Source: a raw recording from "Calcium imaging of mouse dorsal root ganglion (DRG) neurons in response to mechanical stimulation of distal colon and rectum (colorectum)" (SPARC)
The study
The authors remove mouse colorectum with its spinal nerves and dorsal root ganglia (DRG) still attached, keep them in warm Krebs solution, stimulate the colorectum by distension, mucosal shear or chemicals, and image whole ganglia to find which sensory neurons respond and where they lie.

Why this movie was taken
It is one of many recordings, made across ganglia, animals and stimuli. It shows the T12 DRG of a male mouse, 13.5 weeks, saline group. VGLUT2 sensory neurons express GCaMP6f (brighter when calcium rises). Only a small share of a ganglion's neurons serve the colon. The stimulus, read from the file name, is probably graded distension (15 to 60 mmHg); onset times are not recorded. Top: widefield fluorescence, reduced in size. Bottom: same field, aligned, showing each spot's rise over baseline relative to its surroundings (black none, white 4%), lightly smoothed; whole-field changes are hidden, and movement, focus shifts, debris or dust can light it up. 180 frames, given as 0 to 21.8 s, one kept in 10, so brief events can be missed. Scale not recorded; the record's frame rate does not fit this file. Not chosen for its content; it may be uneventful.

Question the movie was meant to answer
Do any neurons in this ganglion change their calcium signal during the recording, and if so, where and when?

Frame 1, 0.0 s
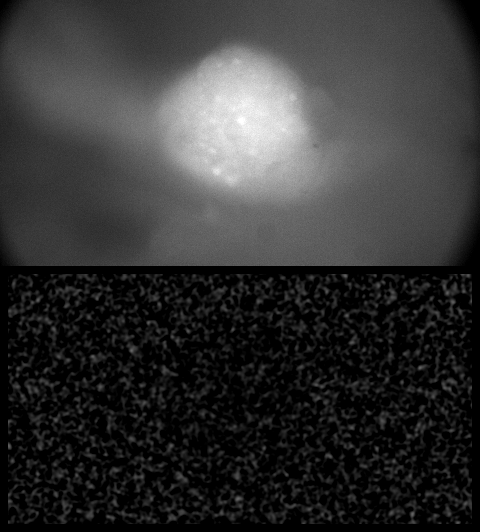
The T12 ganglion holds the cell bodies of sensory neurons, each with one axon branch running out to the body and another into the spinal cord. It rises as a bright dome, joined on one side by a broad, blurred band and on the other by a fainter extension, probably the spinal nerve and dorsal root, though the frame cannot say which is which. Most of its neurons serve other tissues; the few supplying the colon are known to reach it mainly through the splanchnic nerves. When distension stretches the gut wall, mechanically gated channels depolarise the endings and spikes travel to the ganglion. If they invade the soma, calcium enters through voltage-gated channels and GCaMP6f brightens within a fraction of a second, then fades as calcium is cleared. The experiment asks which somata do this.

For now the ganglion appears to be at rest. A few cell bodies, one near the centre and a small cluster at the lower edge, stand out from the hazy glow, but brightness alone could mean more indicator, a shallower position or higher resting calcium. The rise map shows only fine, scattered grain, on and off the ganglion, so no neuron is detectably above its baseline.

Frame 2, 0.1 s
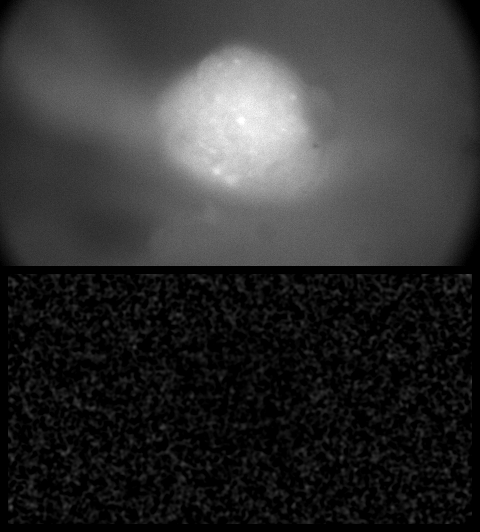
The ganglion's neurons stay quiet over this first tenth of a second. The bright cell body near the centre and the cluster at the lower edge keep their places and look about as bright as before, and no cell-sized spot lights up in the rise map. The grain there is slightly fainter than at the start and still spreads across tissue and background alike, which marks it as camera noise rather than calcium.

This says little yet about whether any of these cells serve the colon. The distension may not have begun, and the interval is about as short as GCaMP6f's own rise, so a neuron that had just begun to fire might not yet stand out. Steady brightness in the standout cells fits a fixed property, such as indicator content, depth or resting calcium, but so short a comparison cannot separate these.

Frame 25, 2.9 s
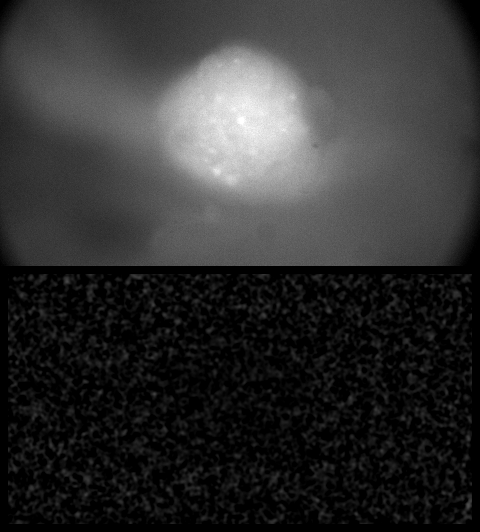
The ganglion's neurons remain at rest through these nearly three seconds. The lower-edge cluster holds its place and brightness; the cell near the centre is too bright for the fluorescence view to register a rise, but the map shows none there. The grain is if anything weaker over the ganglion than around it, as expected where more light makes noise a smaller fraction of the signal, so a soma rising by a few percent near the surface should have stood out.

This interval is long enough to matter: newly begun, sustained firing would have built up calcium in a soma within it. Single spikes, deep cells, or a neuron already firing steadily, whose raised calcium would be counted as its baseline, could still be missed. The steadiness of the standout cells fits a fixed difference in indicator content, depth or resting calcium better than bursts of firing. The colon may not have been stretched yet, its pressure may be below threshold for any afferent housed here, or no responsive colon neuron may be in view; with no onset time, the movie cannot tell these apart.

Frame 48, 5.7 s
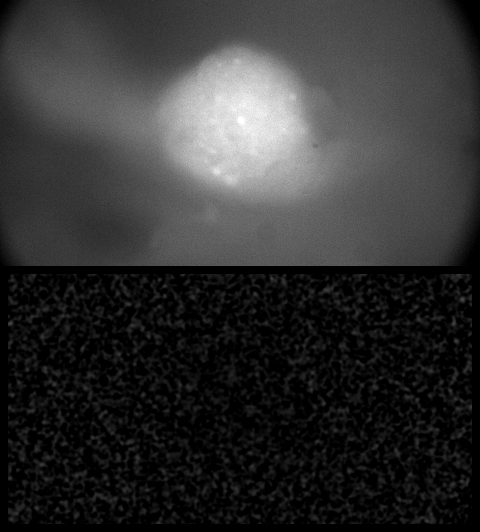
The ganglion's neurons stay quiet from 2.9 to 5.7 s. No soma builds up calcium: the cell near the centre and the cluster at the lower edge hold steady, and faint specks in the rise map come and go from one moment to the next without settling on any cell. GCaMP6f signals generally take a few tenths of a second to fade, so a bout of repeated firing in a well-focused neuron should have left a cell-sized spot lasting across successive views.

This continued silence fits what is known of sensory somata in healthy ganglia, most of which fire little or nothing without a stimulus. It argues against new or bursting activity in the visible surface cells, but not against steady discharge, which would only hold calcium at a constant raised level, nor against isolated spikes, activity in deeper cells, or a slow calcium change shared by the whole ganglion, which the map would hide. Whether the colon has been stretched yet remains unknown.

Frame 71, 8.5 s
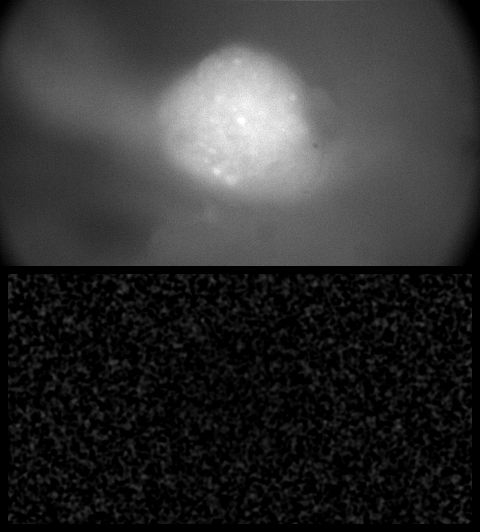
The ganglion's neurons show no detectable calcium response between 5.7 and 8.5 s. The cell near the centre and the lower-edge cluster stay steady, and the specks in the rise map change from moment to moment without settling on a soma. The ganglion also holds its position, so nothing suggests that colon movement is tugging on it through the attached nerves, though a well-pinned preparation might not move even during distension.

The quiet is informative only about afferents that could have begun to fire. In other work, stretch-sensitive muscular afferents with low thresholds are rare in the splanchnic pathway, about 10% of its mechanosensitive fibres, while its serosal and mesenteric afferents need noxious stretch, above about 40 mmHg [PMC6288476]. Low pressure would therefore probably leave most colon neurons here silent, as would no stretch at all.

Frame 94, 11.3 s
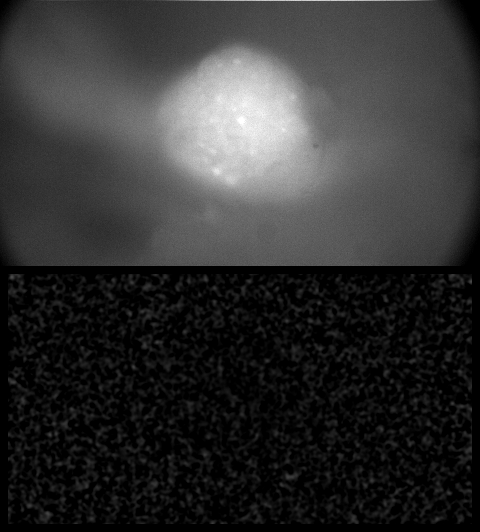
The ganglion's neurons still show no detectable calcium response from 8.5 to 11.3 s, just past the halfway point. The cell near the centre and the lower-edge cluster stay steady, and the rise map's faint specks change places between views, on tissue and background alike.

A well-focused soma that began a sustained train should have brightened across several views, so a new tonic response in the visible surface cells is unlikely here. That excludes less than it would in a sacral ganglion. In other work, pelvic muscular afferents adapt slowly to held distension, whereas their splanchnic counterparts, the kind expected at T12, adapt faster [PMC6288476]. A brief burst, or a few spikes that failed to invade the soma, could therefore have escaped. Tracing also finds only a few scattered neurons at T12 from the distal colon, with more from the proximal colon [PMC11263295], so responsive cells could lie below the focal plane, and the colon may simply not be distended yet.

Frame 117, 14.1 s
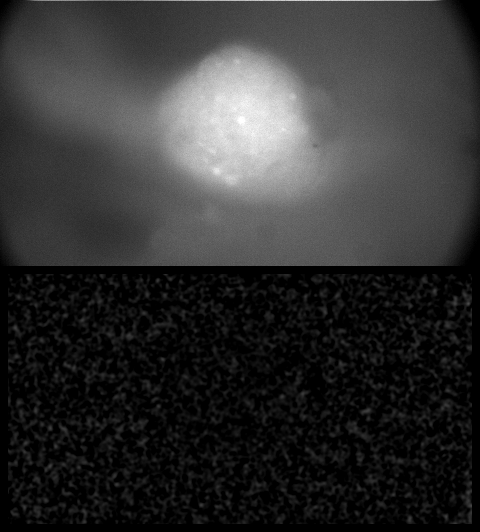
The ganglion starts to be jostled between 11.3 and 14.1 s, while its neurons give no convincing calcium response. The cell near the centre and the lower-edge cluster show no clear rise. After a still first half, the whole ganglion jerks at 12.1 s and settles slightly displaced from about 13.9 s, each time by well under a tenth of a soma's width. Patches appear in the rise map near the edge on the side of the fainter extension at those moments: a compact one at 12.1 s, a diffuse one from about 12.5 to 13.3 s, and a compact one again at 13.9 to 14.0 s.

The compact patches are about the size of a soma and lie on a bright cell body, so firing there deserves a thought. But both come with the shifts and have neighbouring areas that dip below the grain, as when a steep bright edge moves, so movement is the likelier source. Bath flow or a pull along the nerves could cause it; the movie does not show which, and it cannot be taken as a sign that distension has begun. The small cell bodies stay as sharp as before, so the ganglion seems not to have drifted in depth.

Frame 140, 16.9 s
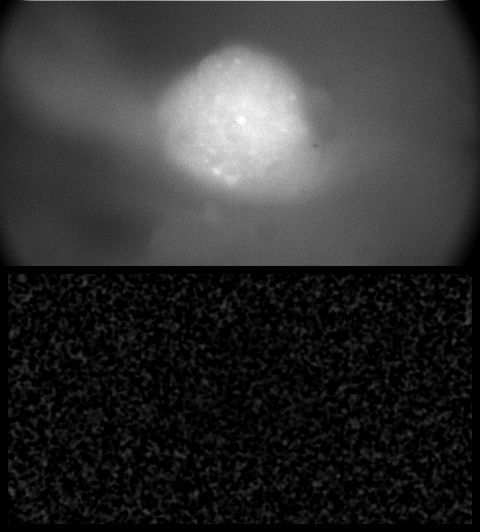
The ganglion's neurons still give no convincing calcium response from 14.1 to 16.9 s. The cell near the centre and the lower-edge cluster show no lasting rise. The edge on the side of the fainter extension flickers twice more in the rise map, as an elongated patch at 14.2 to 14.4 s and a diffuse one at 14.9 to 15.2 s that is gone by 15.6 s. Then it goes quiet.

A brief burst in a small soma on that flank is possible, since half a second is enough for much of a small GCaMP6f signal to fade. However, the patches are irregular, change shape between views and lie on the same steep edge that lit up when the ganglion shifted, so continued slight movement is likelier. The ganglion keeps its slightly displaced position through these seconds and its small somata stay about as sharp as before, so a neuron that fired elsewhere on the surface should still have been detectable. A rise that stayed on one soma or recurred there would be better evidence of a response. Whether the colon is distended remains unknown.

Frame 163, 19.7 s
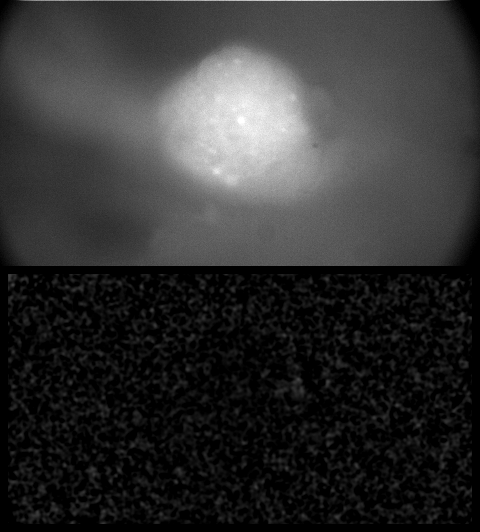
One small sensory neuron fires a brief burst here, the first convincing calcium event of the recording. The cell lies among the small cell bodies just above the lower-edge cluster, touching one that is bright at rest. Its fluorescence jumps about 5% above the local glow by 18.3 s, stays near that level, peaks at about 7% at 18.6 s, then falls with a time constant near 0.5 s and is back at baseline by 19.7 s. This is the course expected when spikes open voltage-gated calcium channels in the soma and buffering and clearance follow. A single spike would have begun to fade at once, so the half-second of raised signal suggests several.

The rise stays fixed on one spot the size of a soma, neighbouring cells do not change, and the ganglion holds still while it climbs, which leaves little room for movement or drifting debris. Its brevity argues against sustained tonic firing. It could be a rapidly adapting or high-threshold colon afferent, a few spontaneous spikes or a neuron serving another tissue; without stimulus timing these cannot be separated. From 19.0 s the ganglion shifts slightly again, and the diffuse patch on the opposite flank at 19.0 to 19.7 s fits that movement.

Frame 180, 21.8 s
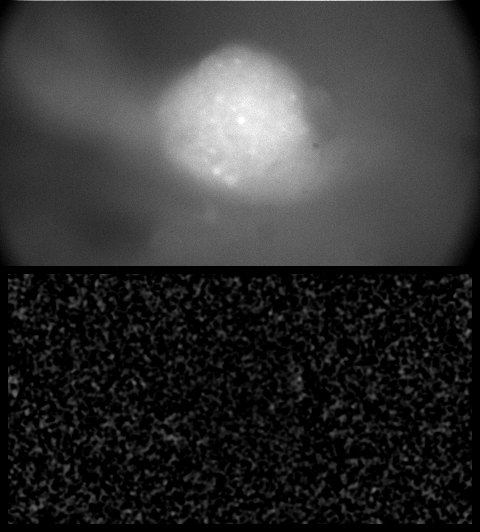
No neuron adds a convincing calcium response in these last two seconds. The small soma above the lower-edge cluster stays at baseline, so its event at about 18.3 s is not repeated, and the cell near the centre also remains steady.

What acts up is the ganglion's edge on the side of the fainter extension. A patch larger than one soma rises there at 20.5 s, shrinks by 21.1 s, is gone at 21.4 s and faintly returns at 21.8 s. At its strongest it borders areas that dip below the surrounding grain, as when a bright edge shifts, so tissue movement explains it better than firing. Bath flow or a pull along the nerves could cause this. The coarser grain at 21.8 s spans the whole field, so it is not neuronal.

Overall, the recording offers one probable brief response, in one neuron. Without stimulus timing or a repeat, it cannot be assigned to colon distension.

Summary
This ganglion houses cell bodies of sensory neurons, a few of which probably supply the colon. Stretch of the gut wall opens mechanically gated channels in their endings, and spikes that invade the soma admit calcium, which GCaMP6f reports. Until about 18 s no visible soma showed a convincing rise, which argues against new, sustained firing in well-focused surface cells but not against constant firing, isolated spikes or activity in deep cells. By 18.3 s one small neuron just above the lower-edge cluster jumped about 5% above its surroundings, peaked near 7% at 18.6 s, then fell with a time constant of about 0.5 s and was back at baseline by 19.7 s, as expected for a short burst followed by calcium clearance. From about 12 s the ganglion was also slightly jostled, by well under a tenth of a soma's width. Patches along the edge facing the fainter extension, at 12.1 to 15.2 s and from 19.0 s to the end, fit that movement better than firing.

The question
The movie answers this in part: yes, one neuron changed its calcium signal, just above the lower-edge cluster, between about 18.2 and 19.6 s. The rise is visible in the fluorescence itself as well as in the map. It stayed on one spot the size of a soma and began while the ganglion was holding still, so movement is a poor explanation. No other cell responded convincingly. The edge patches are not good evidence of firing: they border areas that dip, accompany small shifts of the ganglion, and also appear at the same edge in a mucosal shear recording of this ganglion. Without onset times, the one response cannot be tied to distension, and its durations depend on an uncertain frame rate.

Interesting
1. The one event was brief and solitary. I am confident that it is neuronal, but not of its cause. In a related mouse preparation, distension ran from 15 to 60 mmHg in 5-second steps, and high-threshold afferents ignored the lowest step [PMC6513768]; if that timing held here, a response late in the movie would suit a high-threshold afferent, but this is a guess. The same spot stayed silent in a shear recording with the same layer label, and a different soma fired late in a second distension recording at another layer. Neither settles it: one trial cannot exclude spontaneous spikes or a neuron serving another tissue. Repeated, timed distension with retrograde labelling from the colon would test its identity.

2. A few somata stayed much brighter than their neighbours from 0.0 to 21.8 s. The difference is clear but its cause is not: more indicator, shallower position, higher resting calcium or steady firing. The cell near the centre is too bright for the fluorescence view to show a rise, so only the map speaks for its quiet. Optical sectioning, a calcium-insensitive reference dye and blocking spikes, with tetrodotoxin-resistant channels included, could separate these.

3. The ganglion was still for its first 11 s and then shifted slightly, with one edge flickering each time. My confidence in movement is high, in a colonic cause low. The attached nerves may be transmitting pull from the colon, but bath flow is as plausible, and the same edge flickers during shear. Recording colon pressure alongside ganglion position, then cutting the nerve or stopping flow, would tell.

